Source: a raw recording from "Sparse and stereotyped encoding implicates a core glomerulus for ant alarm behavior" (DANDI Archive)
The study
The authors image odour-evoked calcium responses in the antennal lobes, the brain's first smell centre, of living clonal raider ants (Ooceraea biroi), and ask how alarm pheromones are represented across glomeruli and how alike this is between individuals.

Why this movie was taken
It is one of many recordings with alarm pheromones, general odorants or paraffin oil (negative control), and belongs to the bilateral imaging set. The ant is a worker 91 days into adulthood. GCaMP6s is in olfactory sensory neurons (ObirOrco-QF2, 15xQUAS-GCaMP6s); a glomerulus brightens as calcium rises in their axons. 4-methyl-3-hexanol (48%) is given from 2.3 to 7.3 s. Both lobes are in view, one above the other; right is anterior. Left panel: fluorescence, fixed contrast, dim planes brightened. Right panel: largest dF/F among planes against the first two volumes, black 0% or less to white +251%; falls are not shown. Two-photon maximum projection of 8 of 33 planes, 15 µm apart, depths 35-140 µm, so depth is lost. 40 frames, about 1.2 s apart, 0 to 47.18 s; 0.77 µm per pixel. Sideways movement was cancelled plane by plane; depth drift and bleaching were not corrected. Movement or drift can cause speckle, patches or bright edges in the right panel.

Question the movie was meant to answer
Does calcium signal change in either antennal lobe around the odour, where, when and for how long, and do the two lobes behave alike?

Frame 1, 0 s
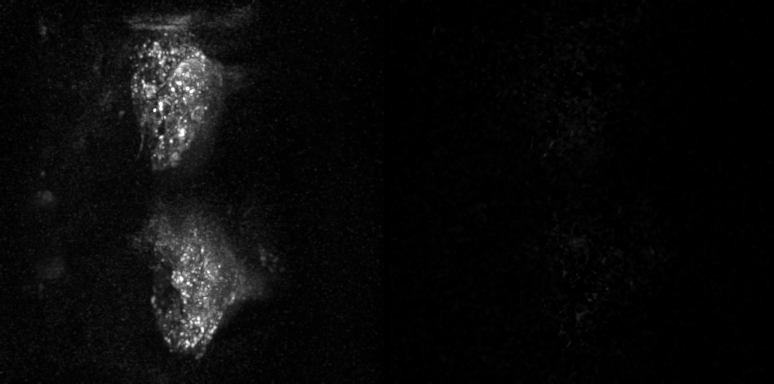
The two antennal lobes are at rest, before the odour arrives. Each receives axons of olfactory sensory neurons from the antenna. In insects, neurons sharing an odorant receptor generally converge on one glomerulus, where they synapse onto projection neurons and local interneurons; clonal raider ants have about 500 glomeruli per lobe (PMC11265976). An odour opens receptor-Orco cation channels on the antenna, spikes travel down the axons, and calcium enters their terminals. GCaMP6s sits in these Orco-positive axons, so the signal reports sensory input to the lobe rather than its output.

The test odour, 4-methyl-3-hexanol, is used here as an ant alarm pheromone; the blend identified from this species' own head is mainly the related 4-methyl-3-heptanone and 4-methyl-3-heptanol (PMC9941220). The experiment asks whether it activates few or many glomeruli, and whether the left and right lobes match.

Resting GCaMP6s already outlines both lobes, with dimmer tissue tapering anteriorly, probably where the antennal nerve enters. The bright puncta may be sensor-rich axon swellings or autofluorescent granules; they are not evidence of activity. Glomerular borders are hard to separate because depths are overlaid. The dF/F map is almost black in both lobes, with only faint scattered speckle. That gives no sign of a spontaneous glomerular response, although this volume belongs to the baseline and must lie near zero.

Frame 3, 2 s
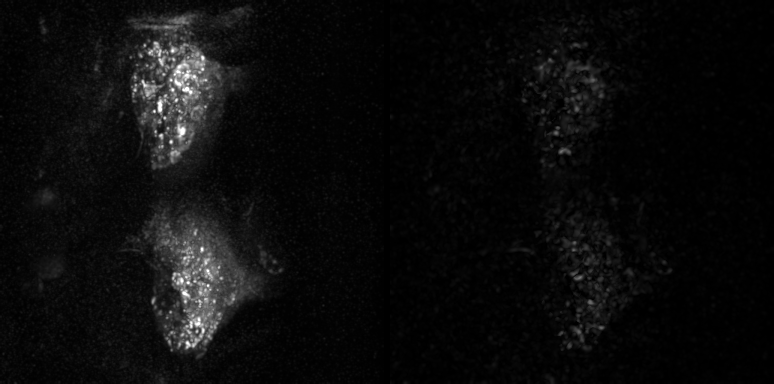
The brain has probably shifted slightly in depth just as the odour is due to reach the antennae, and no clear glomerular response can be separated from that shift. Both lobes fill with fine dF/F speckle in this volume, after staying almost dark at 1 s. The speckle is weak, grainy and spread through each lobe, whereas input from a few receptor types should light compact, glomerulus-sized patches.

Structures outside the lobes argue for movement too: thin strands and a small ring-like profile beside the lower lobe come into focus and give dF/F edges, and the curved border inside the upper lobe fades. A muscle contraction or haemolymph pulsation could do this, and whether the odour provoked it cannot be told from one volume. This is also the first volume outside the baseline, so some extra speckle is expected. A faint early calcium rise in the sensory axons remains possible; a real response should become smoother and persist in the same places.

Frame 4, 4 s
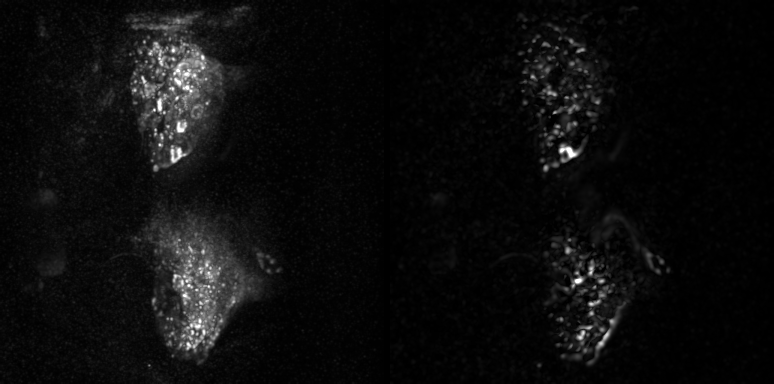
The whole brain has been displaced further in depth while the odour is on, and this movement, rather than sensory input, probably accounts for most of the brightening. Both lobes have gone from faint speckle to strong, fine-grained dF/F. A bright rim follows the anterolateral border of the lower lobe, and an arching strand joins the ring-like profile beside it. Calcium in olfactory axons would not light structures outside the lobe or trace its outline. The anterior part of the upper lobe is also more sharply outlined, as if different tissue has entered the sampled planes.

A compact, near-saturated patch lights at the midline-facing end of the upper lobe, where a weak spot was already present at 2 s. Axons converging on one or a few glomeruli could look like this, but it lies against a bright border, and the same patch lights in this ant when paraffin oil alone is given, together with the rim and the strand. It is therefore better explained by displacement than by odour. The lower lobe shows no counterpart. No site yet stands clear of the grain in either lobe, so there is no trustworthy sensory response about a second into the odour.

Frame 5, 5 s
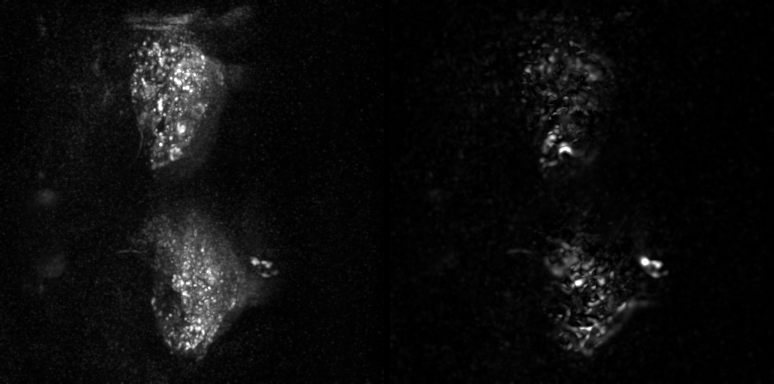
The brain is still moving during the odour, and both lobes have swung part of the way back toward their earlier depth, the lower one more clearly. Its anterolateral rim has weakened and shifted, while the ring-like profile beside it has become a cluster of intense beads. The upper lobe's grain looks softer, though its planes remain about as different from the baseline as at 4 s.

The near-saturated patch at the midline end of the upper lobe persists but has narrowed to an arc, a shape that suits a displaced edge better than a filled glomerulus. Smoother, weaker patches in the posterior, midline-facing part of the lower lobe appear in the same volume as the beads, so they are probably tissue brought into the planes, although calcium in sensory axons cannot be ruled out from one volume. The more interesting change is a faint diffuse glow at the anterolateral side of the upper lobe. It could be the first calcium entering one set of sensory axons, about 2.5 s after the odour command, but it does not yet exceed the strongest motion grain and the lower lobe has nothing firm to match it.

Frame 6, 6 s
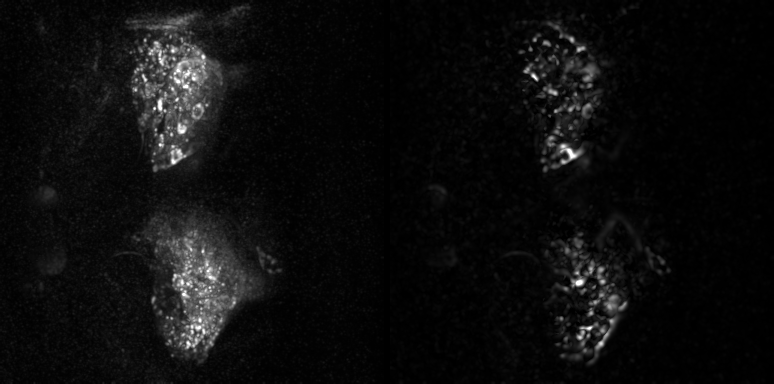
The first credible sensory input reaches both lobes, between 5 and 6 s, while the odour is still on. A rounded patch appears near the anterolateral rim of the lower lobe, its mean dF/F jumping from about 40% to 90%, and the glow in a roughly mirrored anterolateral place in the upper lobe strengthens to about 80%. Both now slightly exceed nearly all other patches of that size in their lobe. Axons expressing one receptor on the two antennae, converging on matching glomeruli, would produce such a pair; motion still contributes, so it is provisional.

The brain is being displaced in depth again: fine grain and a bright border return across the upper lobe, the arching strand beside the lower lobe is back, and the intense beads near it have dimmed. Such reversals within about a second suggest repeated movement, perhaps muscular, rather than steady drift.

In the upper lobe, the planes cut through hollow, ring-like profiles, probably glomeruli whose Orco axons lie mainly in an outer shell. The bright arc at its midline end has joined one such ring, but this site also lights under paraffin oil, so it is refocused tissue. The smooth posterior patches in the lower lobe have broken into grain, and the compact spot deeper in that lobe has a motion-lit counterpart under paraffin oil too.

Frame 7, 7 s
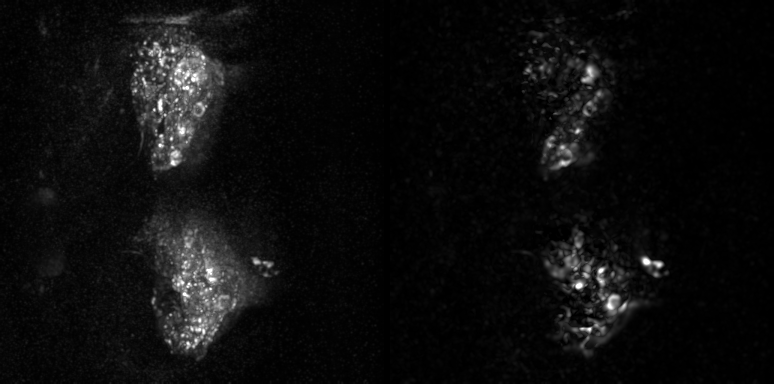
Sensory axons are now carrying calcium into a few glomeruli on both sides as the odour ends. In the lower lobe, the rounded anterolateral patch has sharpened into a bright ring, probably Orco axons in the shell of one glomerulus, at about 140% mean dF/F. A second site, a doublet in the mid-anterior part of the lobe, has risen to about 115%. The upper lobe's roughly mirrored anterolateral patch has climbed to about 125% even as the grain around it fades. All three exceed almost every other patch of their size in their lobe, which movement of the whole tissue would not explain. They stay dark when this ant is given paraffin oil alone.

The brain has meanwhile swung back toward its 5 s position: fine grain fades across the lateral part of the upper lobe, the arching strand vanishes and the beads beside the lower lobe flare again. The smooth posterior patches of the lower lobe return with the beads, so they probably follow the displacement. The compact spot deeper in the lower lobe persists, but a spot in the same place lights under paraffin oil, so it is more likely a bright punctum crossing the planes than calcium. The upper lobe's midline ring has dimmed and spread into neighbouring profiles.

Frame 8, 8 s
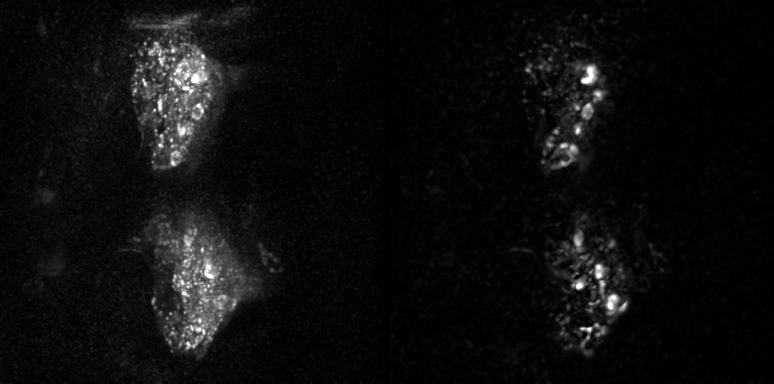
A limited set of glomeruli in each lobe is filling with axonal calcium, about a second after the odour command ended. Along the anterior side of the upper lobe, a chain of compact, smooth-edged patches stands out: the anterolateral patch has become near-saturated, a second small patch appears beside it, a ring below has turned into a filled oval, and a smaller spot brightens nearer the midline. In the lower lobe, an oval near the midline brightens, the mid-anterior doublet becomes solid, and the anterolateral ring has become a pair of solid patches. The anterolateral pair therefore strengthens in both lobes, and the doublet may have its own partner in the upper chain.

The brain is still moving, since the beads beside the lower lobe have nearly vanished, and rings filling in could partly mean the planes now cut different parts of the same glomeruli. The upper midline ring and the spot posterior to the doublet stay bright too, but both places also light with movement under paraffin oil, so I leave them out. The lower lobe's posterior patches have broken up again, so they look motion-dependent. Brightness after offset could reflect lingering odour, continued firing or GCaMP6s's slow decay.

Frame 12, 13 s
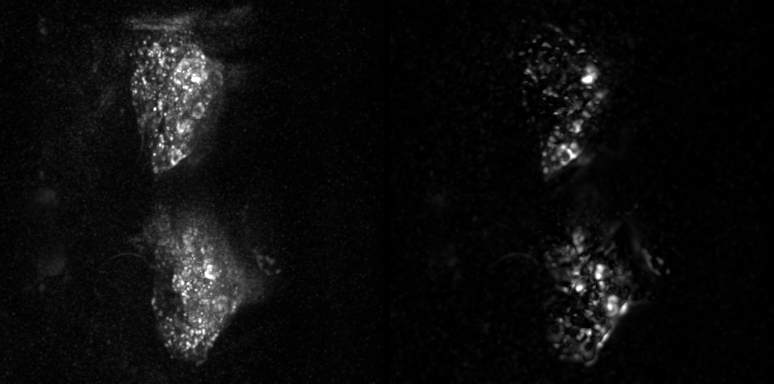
A small set of glomeruli in both lobes holds raised calcium after the odour ends, and the weaker members are now fading. Around 10 s the brain lay closer to its baseline position than at any time since the odour began: fine grain and the beads beside the lower lobe subsided, yet the anterior chain in the upper lobe stayed bright, as did three sites in the lower lobe: the midline oval, the mid-anterior doublet and the anterolateral pair. Displacement explains these poorly. Paraffin oil alone leaves these sites dark in the same ant, and another trial with this odour lights the three lower sites and much of the upper chain again, so odour-driven sensory input is the better reading.

By 13 s the midline oval has fallen to about 60% of its peak and the oval in the upper chain to under half, while the anterolateral patches remain strong on both sides and the doublet has hardly declined, nearly 6 s after offset. GCaMP6s decay alone probably would not last that long; lingering odour or continued firing may contribute.

The upper lobe's midline ring largely disappeared at 10 s, leaving one small round patch, and returned with renewed movement, so the ring itself is not a response. The spot posterior to the doublet likewise smeared and recovered. The lower lobe's bright border is motion again.

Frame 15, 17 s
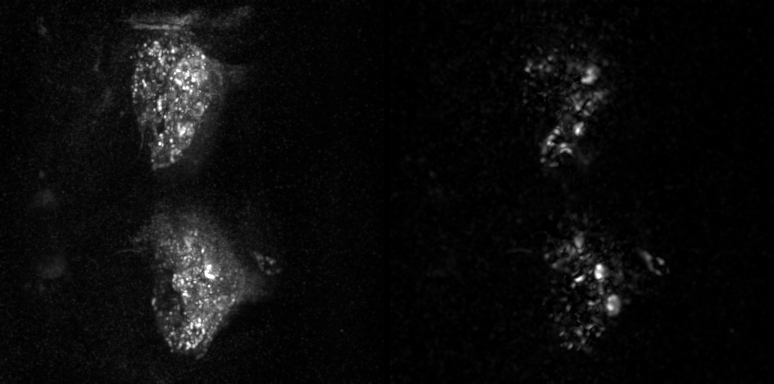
Calcium stays raised in a few sensory-axon targets almost 10 s after the odour ends, while much of the motion-related dF/F subsides. In the lower lobe, the mid-anterior doublet and the anterolateral oval hold their place and compact shape in every volume, even as the surrounding grain changes and the beads beside the lobe vanish at 16 s and return. The bright border fades away without them, which strengthens the case for sensory input. The doublet is the most sustained: it peaks only now, at about 15 s, so its axons either keep firing or clear calcium more slowly. The midline oval also persists, though more weakly.

The anterolateral pair fades together. The upper patch falls from about 130% to 105% mean dF/F and the lower oval from about 150% to 115%, so they give no sign of recovering at different rates. A smaller patch nearer the midline remains in the upper lobe and could match the lower doublet, though identity across lobes cannot be settled with depth projected away.

The spot posterior to the doublet again smears into a streak, and the upper midline ring keeps changing shape; both follow movement. Lingering odour or prolonged firing could sustain the stable sites; slow drift could add to their brightness.

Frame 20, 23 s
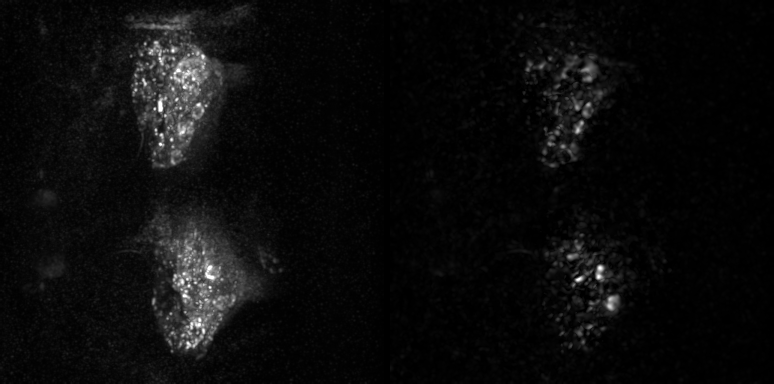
The anterolateral glomeruli of both lobes and the lower lobe's doublet still hold raised calcium in their sensory axons about 16 s after odour offset, while the weaker sites fade toward the background grain. The brain moves strongly again around 19 s: the beads beside the lower lobe flare and its border lights up. The anterolateral oval dims then and sharpens again by 23 s as grain and beads subside, so part of its dip was displacement rather than axons falling silent and firing again. The mid-anterior doublet stays bright throughout, at about three quarters of its peak, but narrows to a crescent at 22 s. It overlies a bright, hooked profile in raw fluorescence, so refocusing may shape its outline. The midline oval has become too weak to separate from grain.

In the upper lobe, the anterolateral patch has fallen below half its peak, yet it still stands above nearly everything else in the lobe, with a smaller patch nearer the midline also persisting. The lower oval is somewhat stronger at 23 s, but the two patches moved up and down with the brain by similar amounts, so this is not good evidence that one side recovers faster. The upper midline ring flares at 19 s with the movement and then fades, confirming that it is unreliable.

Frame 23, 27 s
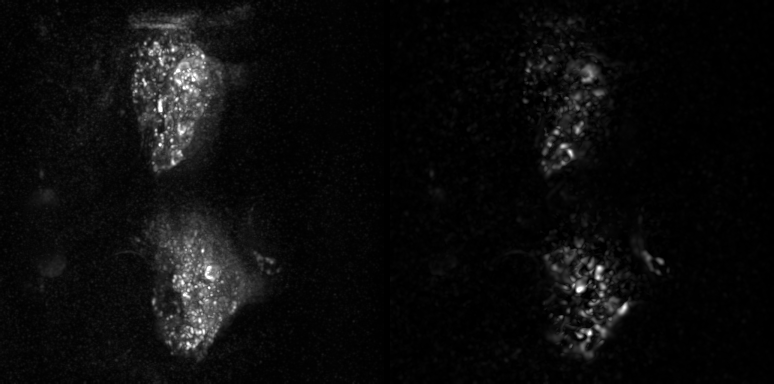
Calcium in the responding axons keeps draining away, and nothing in this interval looks like new sensory input some 20 s after odour offset, although the brain moves strongly again. Grain spreads across the lower lobe from 24 s, the upper lobe's midline ring flares by 25 s, and by 27 s the lower lobe's anterolateral border and the beads outside it light up, as in earlier displacements.

The lower lobe's anterolateral oval splits at 24 s, becomes a faint hollow ring at 25 s and is dim at 27 s, beside the bright border. Its dF/F falls to about 60% in steps that continue its earlier decline, and the planes probably also cut a different level of that glomerulus, so recovery and refocusing act together. The mid-anterior doublet narrows at 25 s but fills again at 27 s, still near 100%, and remains the steadiest site.

In the upper lobe, the anterolateral patch persists and at 27 s is at least as bright as its lower counterpart. The pair therefore reverses its order from 23 s, which argues that their apparent differences come from unequal displacement rather than from different recovery of the axons. The spot posterior to the doublet smears and re-forms with the movement.

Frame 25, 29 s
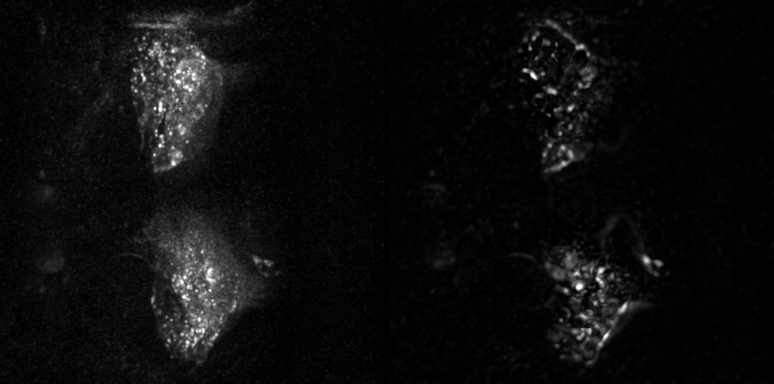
The brain is displaced further in depth, this time visibly on both sides, and nothing here needs new sensory input. The upper lobe's anterolateral border lights as a thin line from 28 s, with coarse dF/F and small hollow profiles behind it, while the lower lobe's matching border lengthens into a continuous edge. Mirrored edges suggest that a shared movement, perhaps muscular, carries both lobes through the planes.

By 29 s the arching strand returns beside the lower lobe while the beads stay bright, so the movement has more than two states. The smooth posterior patches return too, more than 20 s after odour offset, which favours displacement over sensory input.

The mid-anterior doublet keeps its average dF/F near 95% through both volumes, although by 29 s its outline has bent into a crooked streak: refocusing reshapes it without removing the signal, so calcium probably persists in those axons more than 20 s after the odour. The anterolateral oval can no longer be separated from the border and grain, whereas its upper-lobe counterpart remains, dimmer, as a diffuse patch. The upper axons thus show residual calcium at least as long as the lower ones, as far as the movement allows a comparison.

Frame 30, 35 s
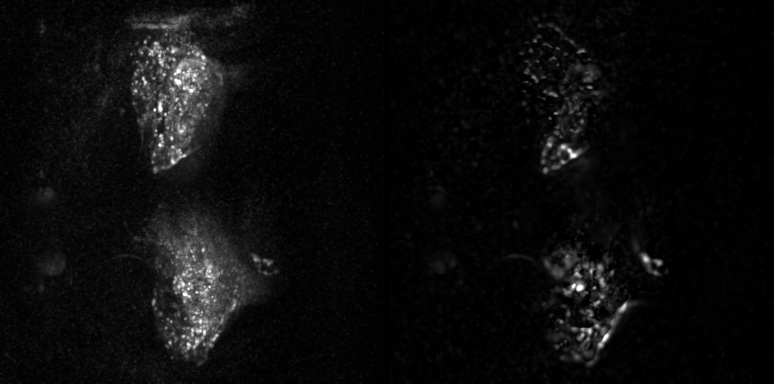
The lower lobe stays displaced while faster movement rocks both lobes around that offset, and no new sensory input is evident by 35 s, nearly 28 s after odour offset. The lower lobe's anterolateral edge remains bright in every volume, whereas the upper lobe's edge fades at 30 s, returns with the arching strand at 31 s, then weakens. The beads vanish at 34 s, when the smooth posterior patches also break into grain, then both return. That coupling again favours displacement over calcium in those patches. The upper midline ring brightens at 35 s as its raw border sharpens, so it too is probably refocused.

The lower lobe's brightest site is now the spot posterior to the doublet. It smears and dims at 31 s, then recovers, as a bright punctum crossing the planes would, and it lights in the same place under paraffin oil. The doublet itself has become a moderate, elongated patch, but its average dF/F falls smoothly from about 80% to 65% whichever way the brain rocks. A steady decline that ignores the movement is what calcium slowly leaving one set of axons would give. The upper anterolateral patch persists faintly; residual calcium remains possible, but drift explains it equally well.

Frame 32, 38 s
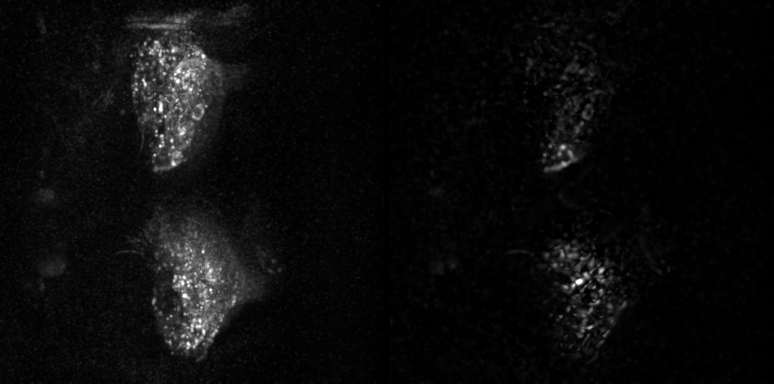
The brain swings back toward its depth at about 25 s, and most of the displacement seen since 27 s relaxes without any sign of new sensory input. At 36 s the upper lobe's anterolateral border and coarse profiles flare as its midline ring dims. By 38 s that border has faded, the beads and edge beside the lower lobe have nearly gone, and the smooth posterior patches have broken into grain. The lower lobe's offset was therefore at least partly reversible, not a lasting drift.

With the bright edge gone, the anterolateral glomerulus of the lower lobe should be easier to see, yet no compact patch returns there, and its upper-lobe counterpart is barely above the grain. Calcium in both sets of axons has probably fallen by 30 s after offset, though remaining grain shows the planes are not back at baseline. The doublet behaves differently: its place is now grainy, but still averages nearly 70% dF/F, above almost everything of its size in the lobe, so its axons probably recover last. A weak hollow ring in the anterior upper lobe matches a raw profile, so it is probably a refocused glomerular shell.

The spot posterior to the doublet stays bright but elongates, as a displaced punctum would.

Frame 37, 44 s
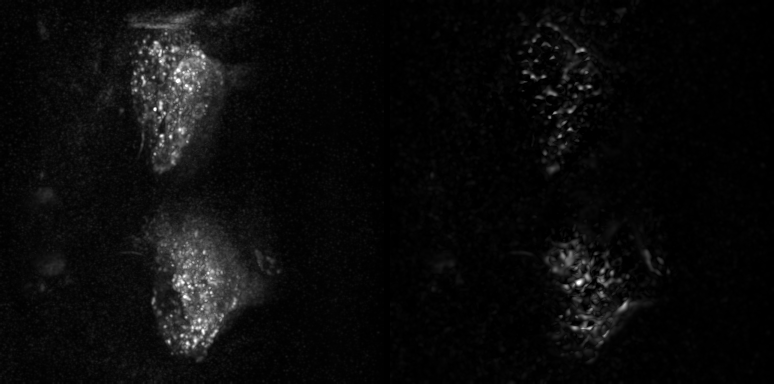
The brain keeps rocking in depth, and neither lobe shows new sensory input by 44 s, almost 37 s after odour offset. In the lower lobe, the smooth posterior patches and the beads outside flare together at 39, 41 and 44 s and fade in the volumes between, so those patches follow the movement rather than calcium. Alternation at every volume is the fastest rhythm this sampling can show; the true muscular or haemolymph pulse could be quicker.

The relaxation I described at 38 s did not last: the lower lobe's anterolateral edge returns at 39 s, peaks at 40 s as the upper lobe's border and coarse profiles light, and never fully clears.

The upper midline ring shrinks to a weak patch after 39 s. The spot posterior to the doublet stays compact through both phases, so the rocking alone does not create it, but slow displacement of a bright punctum still could. No compact patch re-forms at either anterolateral glomerulus, consistent with recovered calcium there, though displacement could hide a residue.

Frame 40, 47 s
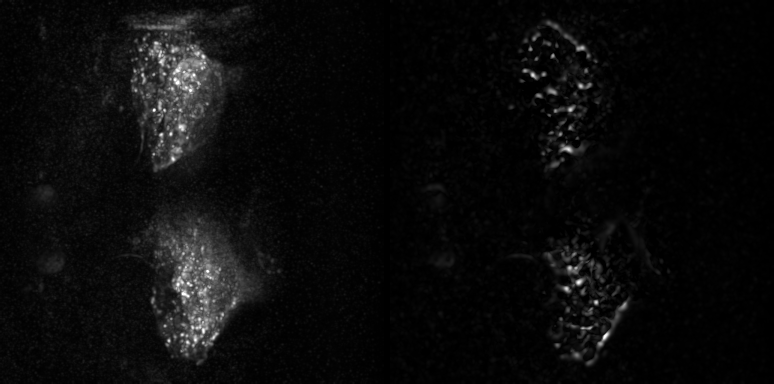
Odour-driven calcium has largely drained from the sensory axons, while the brain keeps rocking to the end. At 45 s both lobes come part of the way back toward their baseline position, and the upper lobe shows only weak dF/F apart from a few spots toward the midline. No anterolateral patch remains there, so those axons have probably recovered by 38 s after offset. This darkness is not proof of a full return: the upper lobe's resting fluorescence is now about a tenth lower than at the start, through bleaching or drift, and since falls are not shown a small residual rise could be hidden.

The lower lobe lights its anterolateral edge and the beads outside it at 45 s, so the tissue there is still tilted or displaced. The doublet sinks from about 50% to 30% dF/F and merges with the grain, the last responding site to fade. At 47 s both anterolateral borders, the upper midline profile and the arching strand light together, without sign of new input. Beads beside the lower lobe show at both 44 and 45 s, so the every-volume alternation I described is not strict. The spot posterior to the doublet peaks at 45 s, then elongates among neighbours, as moving tissue would.

Overall, the odour response is a few glomeruli per lobe, with a roughly mirrored anterolateral pair strongest. It outlasted the odour on both sides and faded at a broadly similar rate in the pair, while the lower lobe's doublet lasted longest.

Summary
Odorant receptor-Orco channels on the antenna drive sensory neurons whose axons end in antennal lobe glomeruli; GCaMP6s reports calcium in those axons, so this is the lobe's input. Both lobes were dark in dF/F at 0-1 s. From 2 s the brain moved in depth, filling both lobes with grain and lighting borders and structures outside them. From about 6 s, during the odour, compact patches emerged in a few glomeruli: a roughly mirrored anterolateral pair, an anterior chain in the upper lobe, and a mid-anterior doublet and midline oval in the lower lobe. They stayed bright at about 10 s, when the brain lay nearest its baseline position. The same three lower sites and much of the chain lit in another trial of this odour in the same ant, and stayed dark with paraffin oil alone, so odour-driven calcium explains them better than displacement. The pair peaked at 8-12 s and fell to half by about 22 s (upper) and 25 s (lower). The doublet peaked near 15 s, fell to half by about 33 s and merged with the grain by 45-47 s. Rocking continued to the end, with no sign of new sensory input.

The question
Yes, in both lobes. Calcium rises in a few glomeruli per side, most credibly the anterolateral pair, with the lower doublet and midline oval and the upper anterior chain also well supported. The response becomes recognisable at 6-7 s, about 4 s after the odour command; movement hides a weaker or earlier onset. It outlasts the odour by at least 15 s in the pair and by about 25 s or more in the doublet. The two lobes behave broadly alike: the pair rises together, and its decline differs by only a few seconds, with the order changing between volumes as the tissue moves. Whether every site has a partner across the midline cannot be told from a projection. The upper midline arc, the spot posterior to the doublet, the bright edges, the beads and the arching strand also light with paraffin oil, so they are motion. One control and one repeat support, but do not by themselves prove, odour specificity.

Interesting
1. The lower doublet outlasts its neighbours, staying above half its peak until about 33 s against 25 s for the anterolateral oval, and in the repeat trial too it is the slower of the two. I am confident of the order, not of the cause: lingering odour on a more sensitive receptor, prolonged firing, slow calcium clearance or sensor saturation could each do it. Measuring odour at the antenna with a photoionisation detector across a dose series, while recording antennal spikes, would separate these.

2. Some glomeruli appear as hollow rings at 6-7 s, suggesting that Orco axons occupy an outer shell, with other neurons perhaps filling the core. In honeybees, axons from one class of olfactory sensilla are mainly restricted to the outer regions of glomeruli (PMC4148592). I am moderately sure of the rings, less of the arrangement here. Fixed lobes stained for GCaMP and synaptic proteins, with projection neurons filled, would test it.

3. The brain moves in depth throughout and displaces the two lobes unequally. Similar movement occurs with paraffin oil, and some raw profiles already change between 0 and 1 s, so odour is not needed to start it; spontaneous muscle or haemolymph pumping is likely. The lower lobe strays less from its baseline in the oil trial, so the odour could still increase the movement, but one trial of each cannot show that. Faster imaging with a calcium-insensitive second fluorophore, muscle recording and repeated blank trials would test it.

